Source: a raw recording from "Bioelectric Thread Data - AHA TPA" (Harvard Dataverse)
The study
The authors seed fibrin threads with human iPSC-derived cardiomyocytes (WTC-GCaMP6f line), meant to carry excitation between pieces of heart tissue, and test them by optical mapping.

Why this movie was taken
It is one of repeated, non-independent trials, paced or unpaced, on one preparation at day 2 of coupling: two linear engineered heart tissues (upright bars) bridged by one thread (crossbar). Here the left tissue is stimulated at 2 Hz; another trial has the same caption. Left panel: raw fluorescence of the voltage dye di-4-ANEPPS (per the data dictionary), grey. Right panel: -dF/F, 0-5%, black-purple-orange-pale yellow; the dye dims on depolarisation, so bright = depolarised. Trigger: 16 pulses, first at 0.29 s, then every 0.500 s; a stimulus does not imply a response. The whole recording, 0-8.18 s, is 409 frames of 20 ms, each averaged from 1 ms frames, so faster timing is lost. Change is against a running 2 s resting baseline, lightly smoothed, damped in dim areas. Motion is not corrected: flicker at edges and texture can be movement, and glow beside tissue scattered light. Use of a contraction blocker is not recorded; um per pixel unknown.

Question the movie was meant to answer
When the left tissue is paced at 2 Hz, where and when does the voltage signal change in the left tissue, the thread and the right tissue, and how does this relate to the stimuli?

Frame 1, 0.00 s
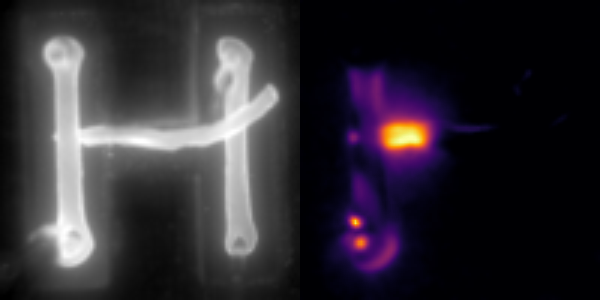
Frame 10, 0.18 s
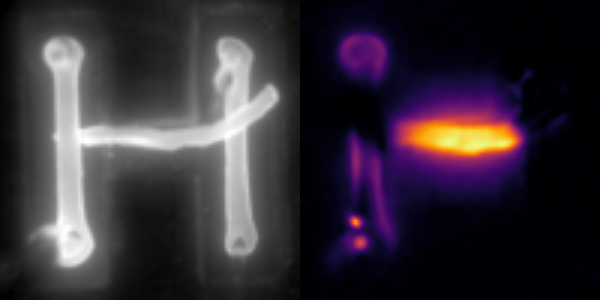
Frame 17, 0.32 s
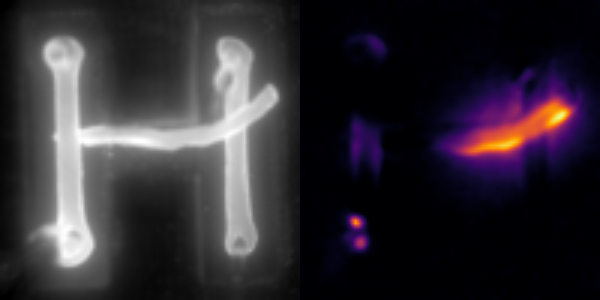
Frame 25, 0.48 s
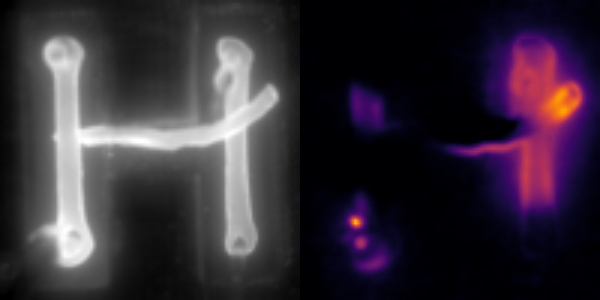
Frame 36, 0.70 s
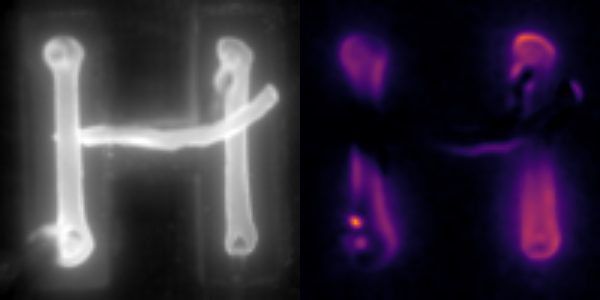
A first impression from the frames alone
About one left-tissue beat in six is followed by a thread beat, after a fixed delay of about 0.24 s. Frames: left waves pass the junction about every 0.59 s, but the thread fires only three times. It is already active at 0.00 s, then starts near 3.41 and 6.95 s. Both visible onsets come about 0.24 s after a left wave reaches the junction (about 3.18 and 6.71 s), six left beats apart. Beats arriving at about 4.37, 4.98, 5.55 and 6.13 s, when the thread is long recovered, evoke nothing. Established: rate-dependent block occurs where coupling is weak. Inference: a high block ratio with constant latency points to a junction near threshold. It does not show the lengthening delay of Wenckebach block. A slow thread pacemaker nudged by left beats could give the same pattern.

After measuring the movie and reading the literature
Thread passes one tissue beat in five or six
In one lab-grown bridge between two strips of human heart muscle, the bridge fired after only every fifth or sixth beat of the fast-beating left strip, always at the same point in that strip's cycle, while all 14 slow beats in unpaced recordings crossed; this looks like a weak electrical contact driven too fast, though the cause was not tested directly.

The tests that would settle the cause, stepping the rate at this contact and isolating the thread, cannot be run on these recordings. What follows separates what is seen from what is inferred.

Seen: with the left tissue stimulated at 2 Hz, it beats about every 0.59 s, as a slow wave climbing the bar past the thread contact. The thread fires three times in 8.2 s, and each wave crosses to the right tissue. In the main movie thread waves are six left beats apart; in replicate 048, five. All five thread waves fall within 7% of the left cycle, which a free-running thread would do about once in a thousand times or less. Delay from just below the contact is 0.39 s in the main movie and 0.44-0.45 s in 048, so it is steady within a trial and not between them. The events are in the raw fluorescence, so filtering did not make them.

In the two unpaced movies of the same contact, 14 of 14 left beats are followed by a thread wave, down to left intervals of 0.92 s, with delay lengthening to 0.25-0.27 s at the shortest intervals. No scorable thread wave occurs without a left beat, and the thread twice waits 3.6-3.8 s for one. Three of three unpaced beats conduct within a second of the previous thread wave, while fast beats fail as late as 2.5 s after one. Thread refractoriness alone therefore does not explain the failures.

Inferred: the contact is near threshold and the fast left wave, whose signal is about a third as large and less than half as steep, is a poor source. Against this, no subthreshold foot was found, with an injection control showing one above 0.1-0.2% would be seen, and conducted waves are no larger than failed ones in the same trial. Rate also differs together with electrode and stimulation. A thread pacemaker entrained by left beats is less likely, not excluded.

The reader's contrast with Wenckebach block is not a test: at 5-6:1 no two consecutive beats conduct. At the opposite contact, in 059, delays do grow before each of two dropped beats.

A lead that stimuli select the conducted beat by shifting left intervals did not hold up well: margins are below a frame, two longer intervals failed, and the stimulus effect has p 0.07 under the stricter null.

The record reports propagation only. N:1 coupling with fixed delay at a new graft contact is published (PMC12477673). What remains is a clear example, in one preparation, of a contact that passes slow beats and blocks most fast ones.

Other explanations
Slow thread pacemaker entrained by left beats (about 18%). For: n:1 with fixed phase is what entrainment gives; no foot on failed beats. Against: in about 33 s unpaced, 0 thread waves without a left beat (the wave in progress at the start of 032 cannot be scored); the thread stayed silent 3.79 and 3.64 s until a left beat came (035: 0.51 to 4.30, 9.32 to 12.96 s), longer than its 3.1-3.5 s intervals in the fast trials. Stimulation could have changed its rate, so not excluded.

Independent free thread pacemaker (about 1%): P about 0.001 or less.

Thread refractoriness alone (about 3%): point 4 above; in 059 the thread follows about 0.67 s intervals, though entered from its other end.

Direct stimulus capture of the thread (about 2%): four onsets at 3.44, 6.98, 2.10, 5.20 s are not at a fixed time after stimuli at 0.29 + 0.5n s.

Motion, scatter or filter artefact (about 1%): raw, propagating signal.

Classical Wenckebach lengthening at this junction: untestable, since no two consecutive beats conduct. It is seen at the opposite junction in 059: left-to-thread delay 0.15, .16, .17, .18, .19, .20, .23 s, drop; then .09, .15, .18 s, drop (2 sequences). That junction cannot stand in for this one.

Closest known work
Nearest: PMC12477673 (opened, passages). Mini engineered heart tissues of hiPSC-CMs grafted in rabbit hearts entrain intermittently, mostly at 2:1 to 4:1, with near-constant delay (89 ± 50 ms, consecutive difference 10 ± 3 ms) and a Wenckebach-like delay in at least one preparation. Same: n:1 response with fixed delay at a new contact. Differs: calcium in the graft, host sinus rhythm, acute, spontaneously active graft, compatible with field-effect coupling.

PMC12787915 (opened, passages): cardiomyocytes on nanofibres newly attached to a monolayer follow every second wave with a long delay about 3 h after contact, at 1 Hz. Same: partial transmission at an immature contact. Differs: single cells, 2:1.

What is left as new: 5-6:1 in an engineered-tissue-to-thread contact that passes 14 of 14 slow beats, in one preparation.

Search results only, not opened: PMC6864514 and PMC5874259 (source-sink mismatch), PMC4935945 (dynamical Wenckebach block).

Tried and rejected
Subthreshold foot on failed beats: none above scatter; injection control shows 0.1-0.2% of F would have been seen. Left wave amplitude or steepness as predictor of conduction: no consistent difference. One fixed threshold interval: rejected, trials conflict. Thread waves at fixed time after stimuli: rejected. Stimulus modulation of the left rhythm: suggestive under shuffling, not significant under circular shifts. No reset of the left tissue by thread waves: holds at the top of the bar within about 0.03 s, but in the main movie the next beat below the junction is late by about 0.05 s (intervals 0.633, 0.625 s), not in 048, so some back-effect is possible. The extra signal in the left bar at thread events lies at the thread stub and overlap and was read as thread crossing the tissue. Re-entry round the lower post as source of the left rhythm: not tested.

